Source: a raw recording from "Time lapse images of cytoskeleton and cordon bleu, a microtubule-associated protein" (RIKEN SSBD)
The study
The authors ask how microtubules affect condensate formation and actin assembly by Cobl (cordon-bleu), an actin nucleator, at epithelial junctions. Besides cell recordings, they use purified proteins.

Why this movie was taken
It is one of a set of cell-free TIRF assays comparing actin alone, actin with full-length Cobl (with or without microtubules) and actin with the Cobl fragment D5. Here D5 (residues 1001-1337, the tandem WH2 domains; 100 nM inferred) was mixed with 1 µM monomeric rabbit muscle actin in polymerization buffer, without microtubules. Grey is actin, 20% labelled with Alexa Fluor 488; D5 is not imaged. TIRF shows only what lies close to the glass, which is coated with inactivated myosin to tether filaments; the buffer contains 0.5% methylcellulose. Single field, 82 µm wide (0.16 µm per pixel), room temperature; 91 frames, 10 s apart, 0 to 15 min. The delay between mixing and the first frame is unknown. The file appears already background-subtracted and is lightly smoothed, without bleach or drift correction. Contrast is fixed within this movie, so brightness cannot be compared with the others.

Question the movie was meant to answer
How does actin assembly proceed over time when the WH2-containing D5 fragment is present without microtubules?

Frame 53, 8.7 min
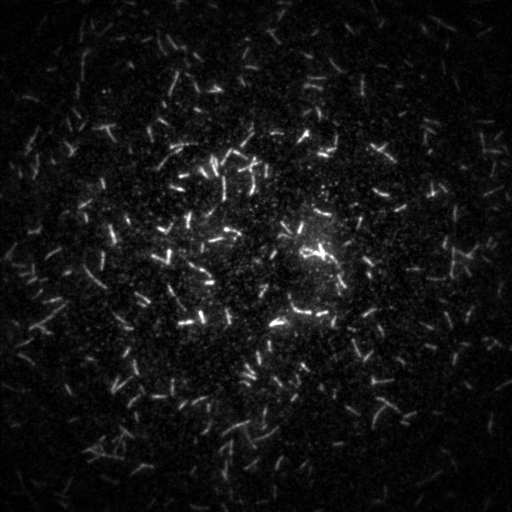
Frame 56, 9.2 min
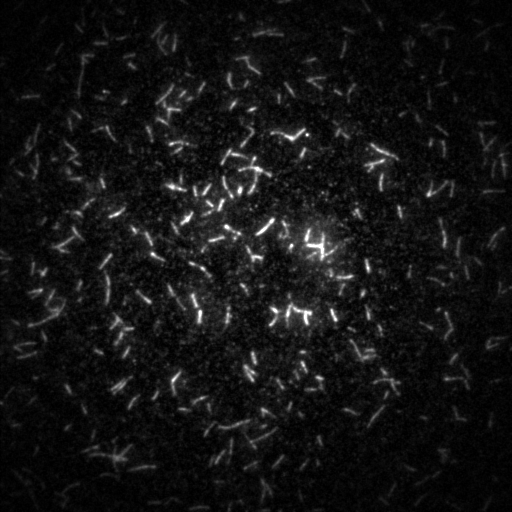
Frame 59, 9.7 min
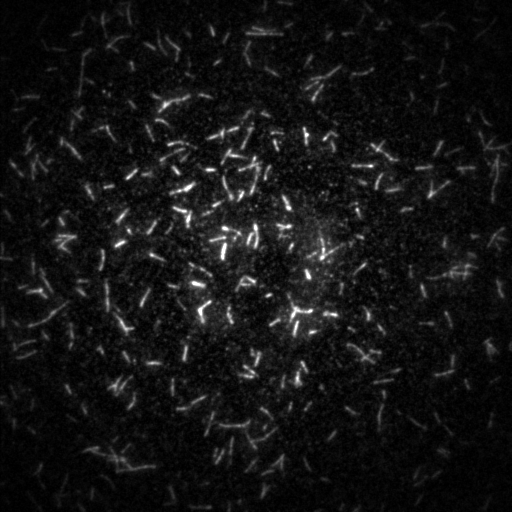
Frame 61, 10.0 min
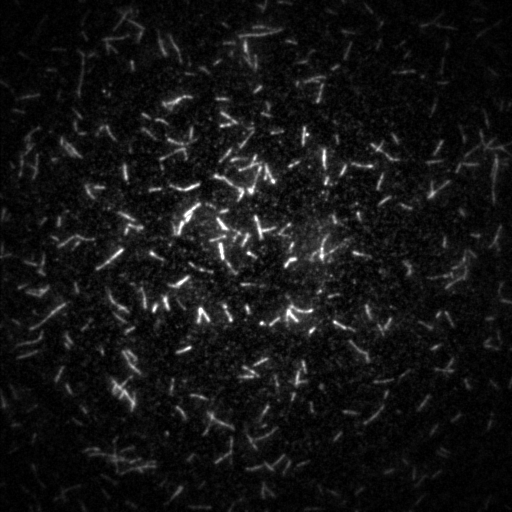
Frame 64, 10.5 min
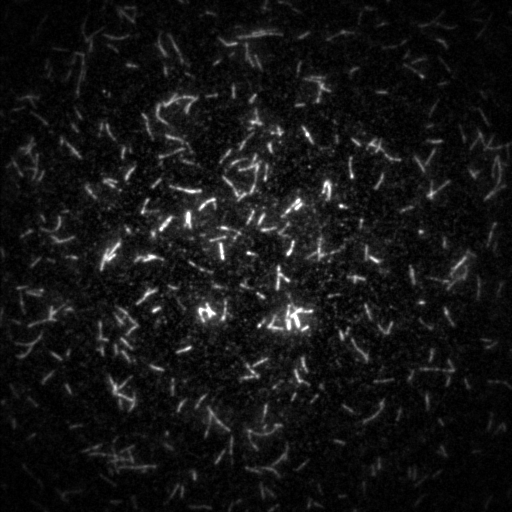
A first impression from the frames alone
Filaments repeatedly meet end to end and form long kinked chains instead of thick side-by-side bundles. Frames: 2-4 µm rods often line up in chains of about 9-17 µm (the hook from 11.0 min, the dashed line near the centre at 12.3 min, the right-edge chain at 11.7 min). Most of these break within 10-20 s. Established knowledge: methylcellulose crowding favours side overlap, which removes the most excluded volume, so it does not obviously predict a preference for ends. Inference: filament ends may be transiently sticky, through annealing attempts or through D5 WH2 arrays bridging ends. Filaments confined to a thin layer and tethered could also meet at their ends by geometry alone. The notes explain single cases by crowding but do not ask whether end contacts are over-represented.

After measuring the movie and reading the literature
Actin rods: no excess of end-to-end contacts found
In one movie of actin with the Cobl fragment D5, short filaments sometimes line up tip to tip into kinked chains, but in none of six measured frames were kinked tip contacts more common than in two random models together, and actin alone forms such chains too.

Three tests this question needs are missing. There is no random model for contact lifetimes, actin alone was not matched to D5 in filament number and length, and D5 itself was not imaged. There is also one D5 movie only. What follows concerns how often tips meet.

When purified actin assembles with the Cobl fragment D5, the glass fills with short filaments, about 2.4 µm long, many of which move between frames. Some line up tip to tip in kinked chains, and these are really there: the hook and arch, the dashed line at frame 75, the right-edge chains.

Do tips meet more than they should? I compared the contacts with synthetic images of the same filaments scattered at random nearby and analysed identically. Kinked end-to-end contacts were below the model allowing overlap in 6 of 6 frames and below the no-crossing model in 4 of 6 (means 92 against 110 and 103). Five further frames at other contact radii pooled to 0.84-0.91 of random. Seeding 15% end-attached filaments gave 118, above the real count in 6 of 6 frames. In actin alone, 2 of 2 movies exceed both random models. A D5-specific preference for kinked end contacts is therefore not supported.

One measurement goes the other way. Objects over 9 µm average 12.7, above random (10.1-10.2) and close to the seeded model (13.2), and exceed it in the last three measured frames. Joints that are nearly straight are merged by the analysis, so they appear only here. Longer filaments or some annealing could explain this. Full-length Cobl and actin alone also have long objects at or above random.

Contacts do not look especially durable: 20% of end-to-end contacts remain after 10 s, against 26% of end-to-side contacts. Yet long objects are not generally fleeting; 42% keep most of their trace for 20 s. In one case, the arch, a separate and brighter filament reached a tip at frame 68 and the link held for about 220 s. This may be annealing, an established reaction, or overlap with a pinned filament.

The lack of thickening differs from actin alone (brightness ratio 0.98 against 1.26 and 1.40), but full-length Cobl behaves likewise (0.90), bleaching may mask some thickening, and strongly bright rods increase in only one of the two actin-alone movies. Methylcellulose bundling is documented.

The best explanation, inferred, is geometry: many short rods in a thin layer, some pinned, often touch by their ends by chance, perhaps with occasional annealing. The source paper could not be read; the dataset record does not mention such contacts.

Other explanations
1. D5 WH2 arrays bridging ends: about 4%. For: chains exist; long objects in excess late. Against: no kinked end-end excess in D5, while 2 of 2 actin-alone movies show one. Untested directly: D5 not imaged.
2. Some true annealing, not specific to D5, in a chance background: about 45% that at least one occurred; compatible with the main explanation. For: one event, the arch: a left arm of at least 3 µm appears in one 10-s step; the weakest point between the arms is 22 at frame 68 (empty 18), 49 at 69, then 26-67 to frame 91. That is too fast for monomer addition at 1 µM actin (established knowledge). Also the long-object excess. Against: the arriving arm was twice as bright (204 vs 102), so a doubled rod may overlap or abut a pinned filament; the link falls to 26-35 at the end.
3. Pinning by inactive myosin keeps ends in place for repeated meetings, as in the V left of the dashed line: likely contributor, about 60%.
4. Segmentation: splitting bent filaments would raise real end-end counts; merging straight joints would lower them. The first cannot explain a missing excess, the second could hide collinear joining.
5. Methylcellulose depletion favouring sides: weak; side-side real/random 1.2-2.1, about 5 per frame.

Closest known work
Nearest: PMC9252579 (opened at passages): end-to-end annealing of actin is well established in vitro, including on a crowded surface (citing Sept 1999, Andrianantoandro 2001, Popp 2007; those not opened). Same: filaments joining by their ends. Differs: modelling study, no Cobl, no contact counts against random rods. Left as new: nothing positive; only the negative count for this movie.
PMC2443286 (opened at passages): methylcellulose from 0.2% bundles actin, with a bundle network at 0.5%. Same: 0.5% methylcellulose. Differs: 9.5 µM actin in bulk; concerns side bundling, not chains.
PMC4559358 (opened at passages): uses Cobl 1001-1337 and cites filament severing by a human Cobl WH2 fragment. Differs: no end bridging in the passages read.
PMC10216264 (opened at passages): TIRF of actin growth with crowders below bundling; no end-end contacts in the passages read.
PMC5753033 (not opened; abstract opening only): WH2 domains of WASP proteins speed filament elongation; not filament-filament bridging.

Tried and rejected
Too low a threshold traced noise (over 2,000 rods) and was discarded. A first simulation batch returned nothing and was rerun smaller. Simulations not matched in total length were replaced. Drift and repeated frames rejected as causes. 'Most chains break in 10-20 s' rejected for long objects. D5-specific lack of thickening rejected: full-length Cobl shows it too.
Could imaging have produced the chains? The file is one TIRF plane over time, not a projection; but rods at slightly different heights can appear to touch, light smoothing closes gaps, and 10-s sampling misses brief contacts. The random images share the rendering width and background, so this cannot create an excess but can make chance contacts look like joints. Saturated pixels are at most 0.15% in sampled frames.
Not run: lifetime null; sensitivity to straight joints; actin alone matched in number and length. Random models keep only coarse local density.

